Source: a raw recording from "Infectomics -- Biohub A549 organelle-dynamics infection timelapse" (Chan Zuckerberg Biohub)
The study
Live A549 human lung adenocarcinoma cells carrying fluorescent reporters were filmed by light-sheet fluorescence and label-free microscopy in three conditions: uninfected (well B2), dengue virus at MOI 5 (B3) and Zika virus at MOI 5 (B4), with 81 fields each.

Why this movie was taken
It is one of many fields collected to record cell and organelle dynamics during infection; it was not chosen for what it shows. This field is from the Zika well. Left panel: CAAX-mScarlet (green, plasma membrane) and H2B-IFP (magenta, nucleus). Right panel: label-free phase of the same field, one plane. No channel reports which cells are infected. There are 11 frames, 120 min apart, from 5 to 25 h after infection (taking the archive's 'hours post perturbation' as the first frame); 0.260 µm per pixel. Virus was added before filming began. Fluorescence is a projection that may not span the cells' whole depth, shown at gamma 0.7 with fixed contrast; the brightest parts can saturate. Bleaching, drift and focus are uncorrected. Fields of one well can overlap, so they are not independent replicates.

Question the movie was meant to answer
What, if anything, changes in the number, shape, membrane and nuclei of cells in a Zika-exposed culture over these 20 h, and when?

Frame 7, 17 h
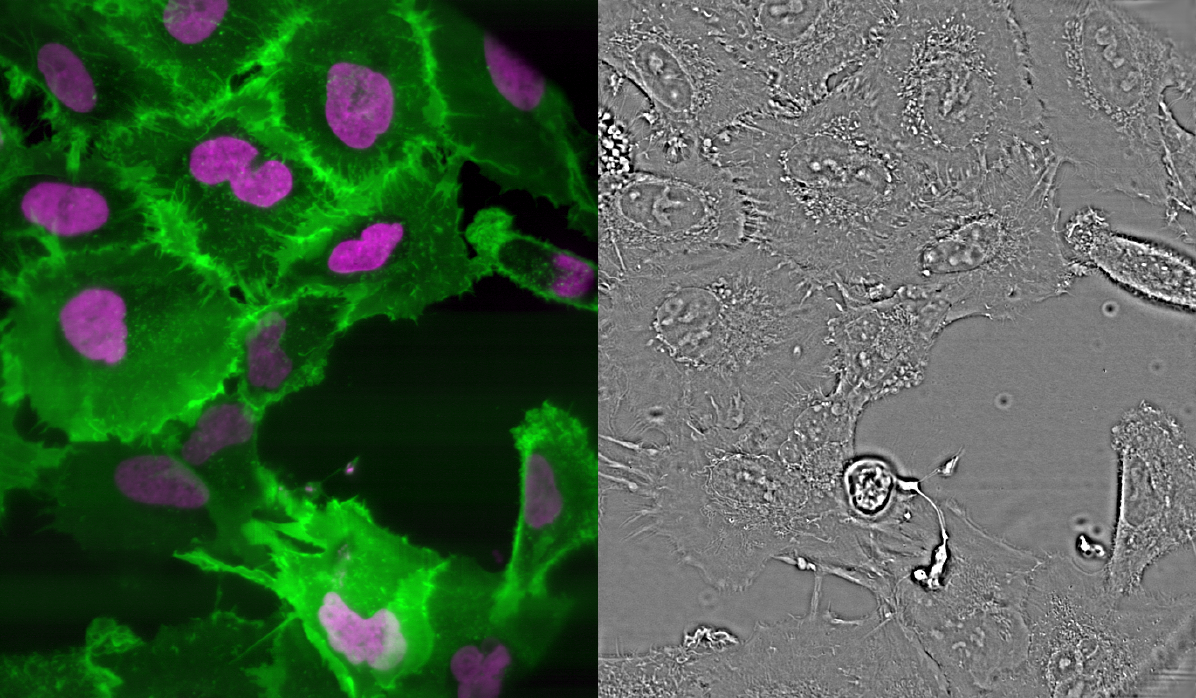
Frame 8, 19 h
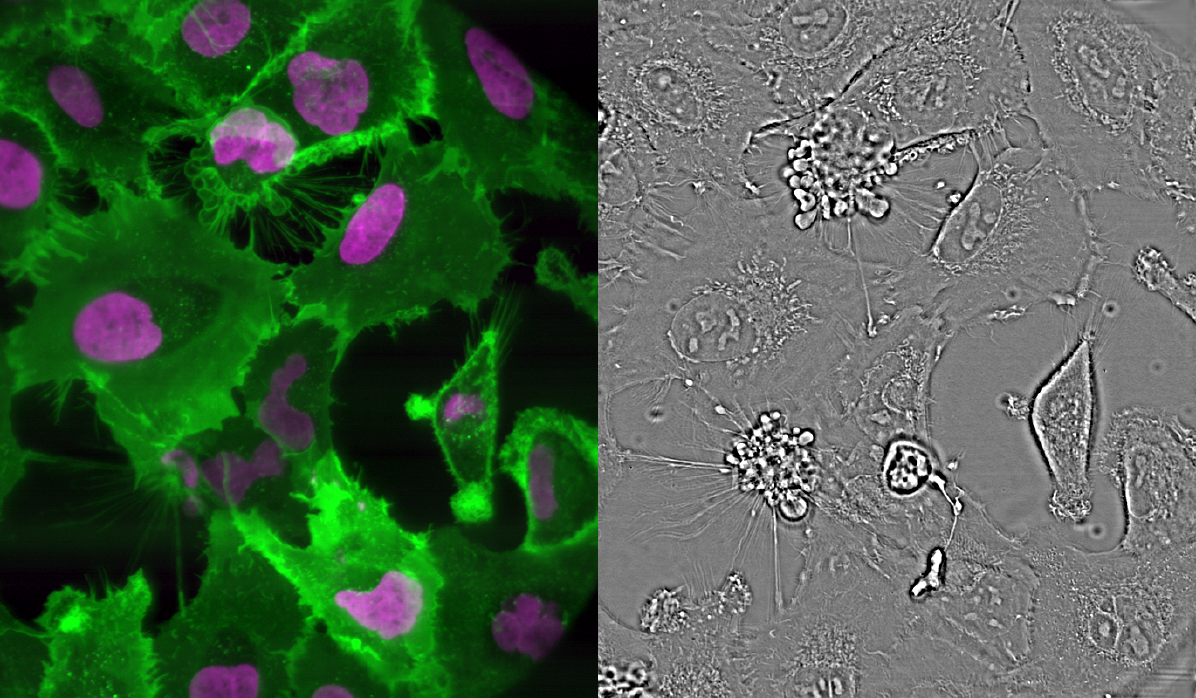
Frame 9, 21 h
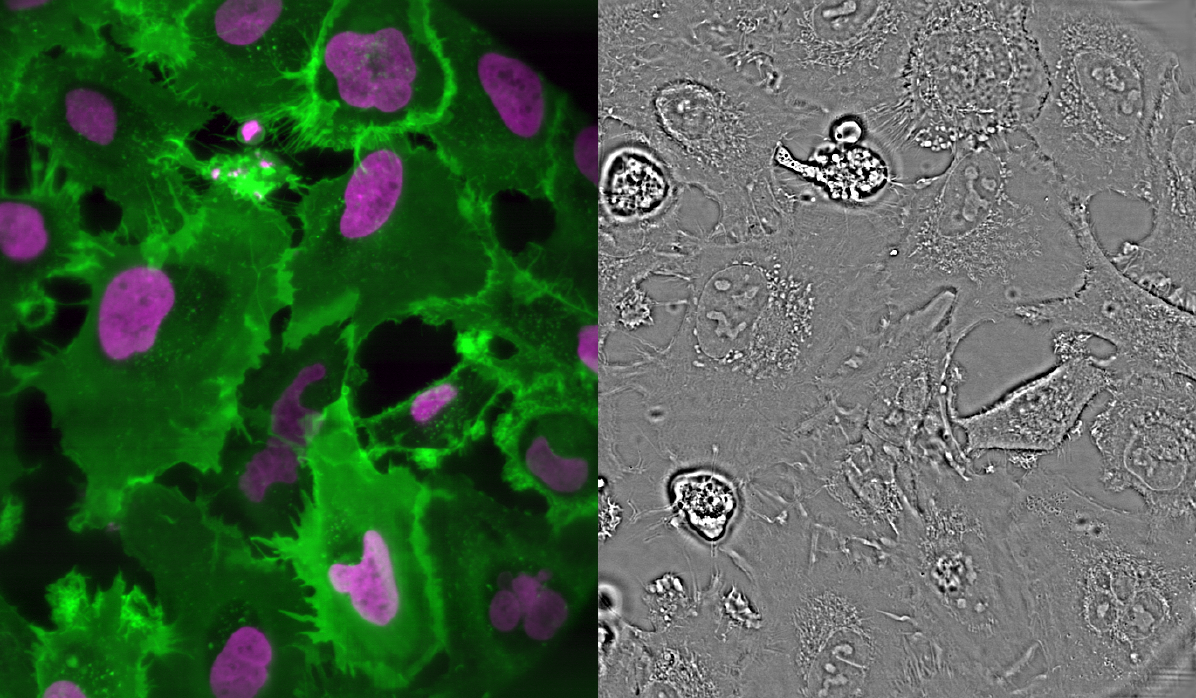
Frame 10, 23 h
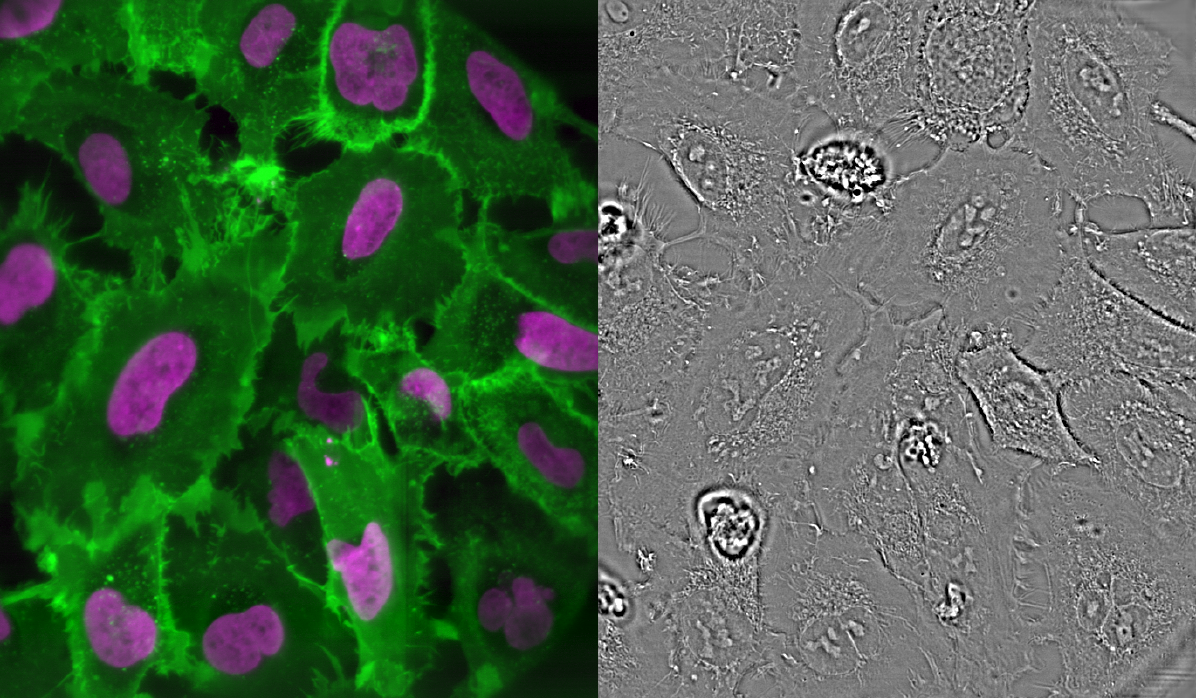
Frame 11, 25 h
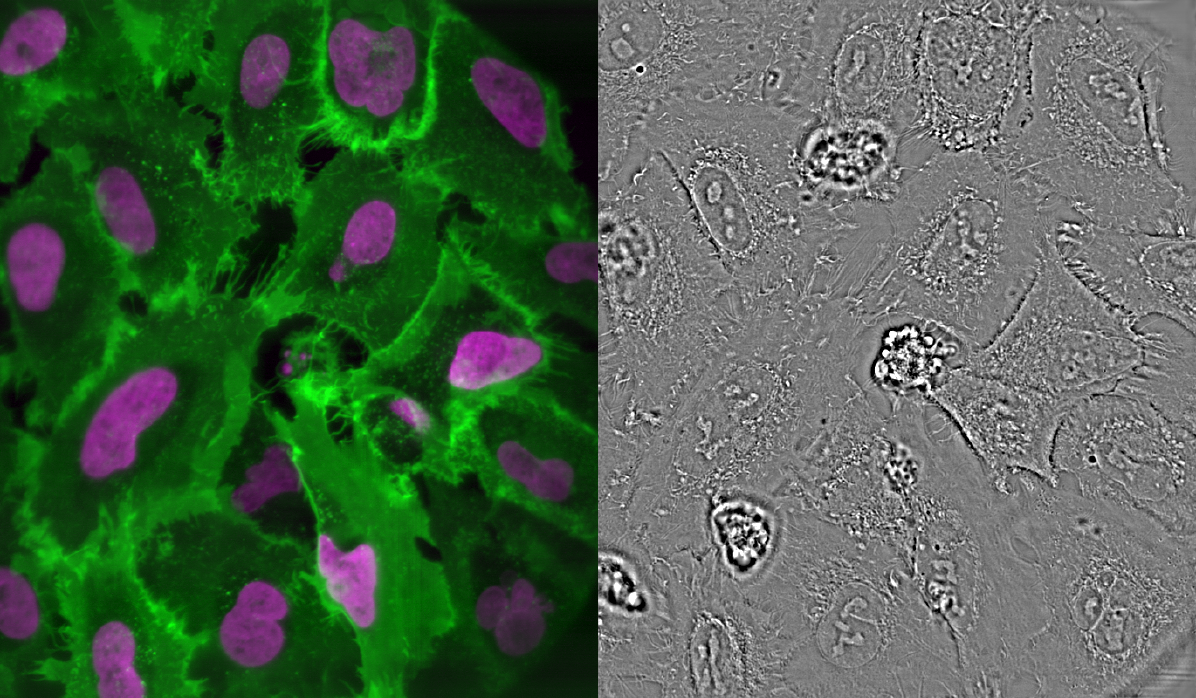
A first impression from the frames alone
A rounded, reporter-poor compartment recurs beside one nucleus and leaves it a wedge. Seen: H2B is a crescent around a hollow at 19 h, a small smooth oval at 21 h, a crescent at 23 h, and at 25 h a small wedge at the rim of a dark, rounded area outlined and dotted by CAAX. The cell stays attached and its chromatin does not fragment. Known: large vacuoles, remodelled flavivirus ER and an internalised cell can each push a nucleus into a crescent. Inference: the CAAX outline at 25 h makes a vacuole or cell-in-cell state worth considering alongside viral ER. A folded nucleus, or a nucleus partly outside the imaged depth, remains possible, and the 21 h oval shows the state is reversible or depends on focus.

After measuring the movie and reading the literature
Dented nucleus in a tall, partly imaged cell
In one cell of a Zika-exposed culture the nucleus looks like a crescent beside granular cytoplasm in 2 of 4 late frames, but no closed vacuole or swallowed cell is visible in any of them, and the image is known to cut off tall cells, so part of the shape may be missing depth.

The decisive tests, the z-stack and ER or viral markers, are not available here, so the cause of this shape is untested.

The finding concerns one cell crossing a gap in a Zika-exposed culture. Its nucleus is a crescent in 2 of 4 frames (19 and 23 h), an oval at 21 h and a wedge at 25 h; these outlines are real and not saturated. A closed compartment is seen in 0 of 4 frames. The one phase plane shows granular cytoplasm, with no lucent cavity, inner nucleus or inner cell outline (4, 11). The hollow contains CAAX dots. The dark area at 25 h lies within a larger polygonal cell, and its bright border merges with surrounding membrane sheets. CAAX-dim zones beside nuclei are common in the other movies (12-16, 33), although this one is dimmer than the median of its frame.

The projection could have produced much of the change. The cell has thick-cell phase edges, its nuclear area is only 69-115 µm2, and its summed H2B goes 276, 495, 675, 325 (10). An intact nucleus is unlikely to halve its histone in 2 h, yet 6-13% of linked nuclei also jump this much, partly through measurement error (17). The hollow-side edge is about twice as soft at 23 h and softer at 19 and 21 h, but not at 25 h (17). The projection demonstrably loses tall objects: a rounded, probably mitotic cell lost about 94% of its thresholded H2B for one frame and returned as two nuclei (23). The bold 23 h crescent probably includes a true dent, which is inference.

Dented nuclei occurred in all five other movies opened, including three uninfected fields. The closest look-alike is in the dengue field at 7-11 h, apparently after a rounded cell with retraction fibres (33, 37). One result goes against an ordinary cause: late dented outlines were 15 of 80 in Zika fields and 4 of 159 in uninfected fields. Cells were counted repeatedly, some were recognisable and each condition has one well, so this is a lead only (33, 37).

The record has no paper (3). The nearest paper opened, PMC10754076, already shows perinuclear ER-rich Zika and dengue replication compartments growing from about 16 h (34); only the idea that they dent the nucleus would be new. Zika vacuolation and entosis are known (28, 35), but this cell lacks their defining features.

The best reading is a small, tall cell with a nucleus dented by ordinary juxtanuclear cytoplasm and incompletely projected, about 65% likely. A viral ER compartment is possible, about 20%; a vacuole or cell-in-cell state is unlikely.

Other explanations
1. ER-rich viral replication compartment denting the nucleus: about 20%. For: Zika well; 19-25 h is within the published window; granular CAAX-poor area; 15/80 against 4/159 late dented outlines. Against: no infection or ER marker; dengue look-alike already at 7-11 h; 5 of 77 uninfected outlines in early frames also dented. 
2. Large fluid vacuole / paraptosis-like vacuolation: about 5%. For: published in Zika infection. Against: granules and no smooth lucent space in the one phase plane in 4 of 4 frames; the cell stays attached and spreads; oval at 21 h.
3. Cell-in-cell (entosis): about 4%. For: a crescent outer nucleus is its textbook sign. Against: no inner nucleus, inner outline or entotic space in H2B, CAAX or phase in 4 of 4 frames; an inner cell above the imaged slab cannot be strictly excluded.
4. Folding or lobing of the nucleus alone: about 6%. For: folded and lobed nuclei occur in all wells. Against: the summed signal changes strongly and the hollow side is dotted cytoplasm.

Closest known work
Nearest: PMC10754076 (opened): live imaging with an ER marker shows ZIKV gathering ER into perinuclear main replication compartments of 50-300 µm2, rising from 16 h; DENV does likewise. Same: place, time window, scale. Differs: ER and viral markers, live imaging in HeLa; passages read do not report nuclear denting. What is left as new: only the unproven idea that such a compartment dents the nucleus in A549 cells.
PMC13517270 (opened): ZIKV replication compartment is toroidal and adjacent to the nucleus; NS3 alone makes a similar one. Differs: ER/viral markers, SNB-19 and HEK293T cells.
PMC8435300 (opened): very large viral factories in glioblastoma cells. Differs: fixed EM.
PMC10766649 (opened): ZIKV gathers ER and cytoskeleton around the nucleus at 24 h. Differs: fixed staining.
PMC9640912 (opened): perinuclear ER signal grows live in DENV infection. Differs: virus and marker.
PMC6971992 (opened): review; cites ER-derived vacuoles and paraptosis-like death in ZIKV (Monel 2017, not opened). Differs: no lucent vacuoles here.
PMC10907354 (opened): entosis review; crescent outer nucleus plus inner cell in a large vacuole. Differs: no inner cell here.
PMC3447744 (abstract only): kidney-shaped nucleus around the HCMV assembly compartment. Same geometry, different virus.

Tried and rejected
Solidity below 0.9 as an automatic crescent score: it flags the target at 19 and 23 h but also merged neighbours, lobed nuclei and mitoses. Late rates were 27% main, 16% second Zika, 1-12% uninfected, 13% dengue; early rates 3% main, 11% second Zika, 15-17% uninfected, 9% dengue (17). The main movie did rise, but the uninfected early rates show the score is not specific. CAAX darkest-disc ratio: confounded by cell-free gaps (33). Edge width: not decisive at 25 h and not unique to the target (17). H2B saturation: rejected (4, 10). The cell's history before 19 h and its birth were not established (11). Not run: z-stack, other phase planes, marker staining, per-cell counting, edge-width test on the look-alikes.

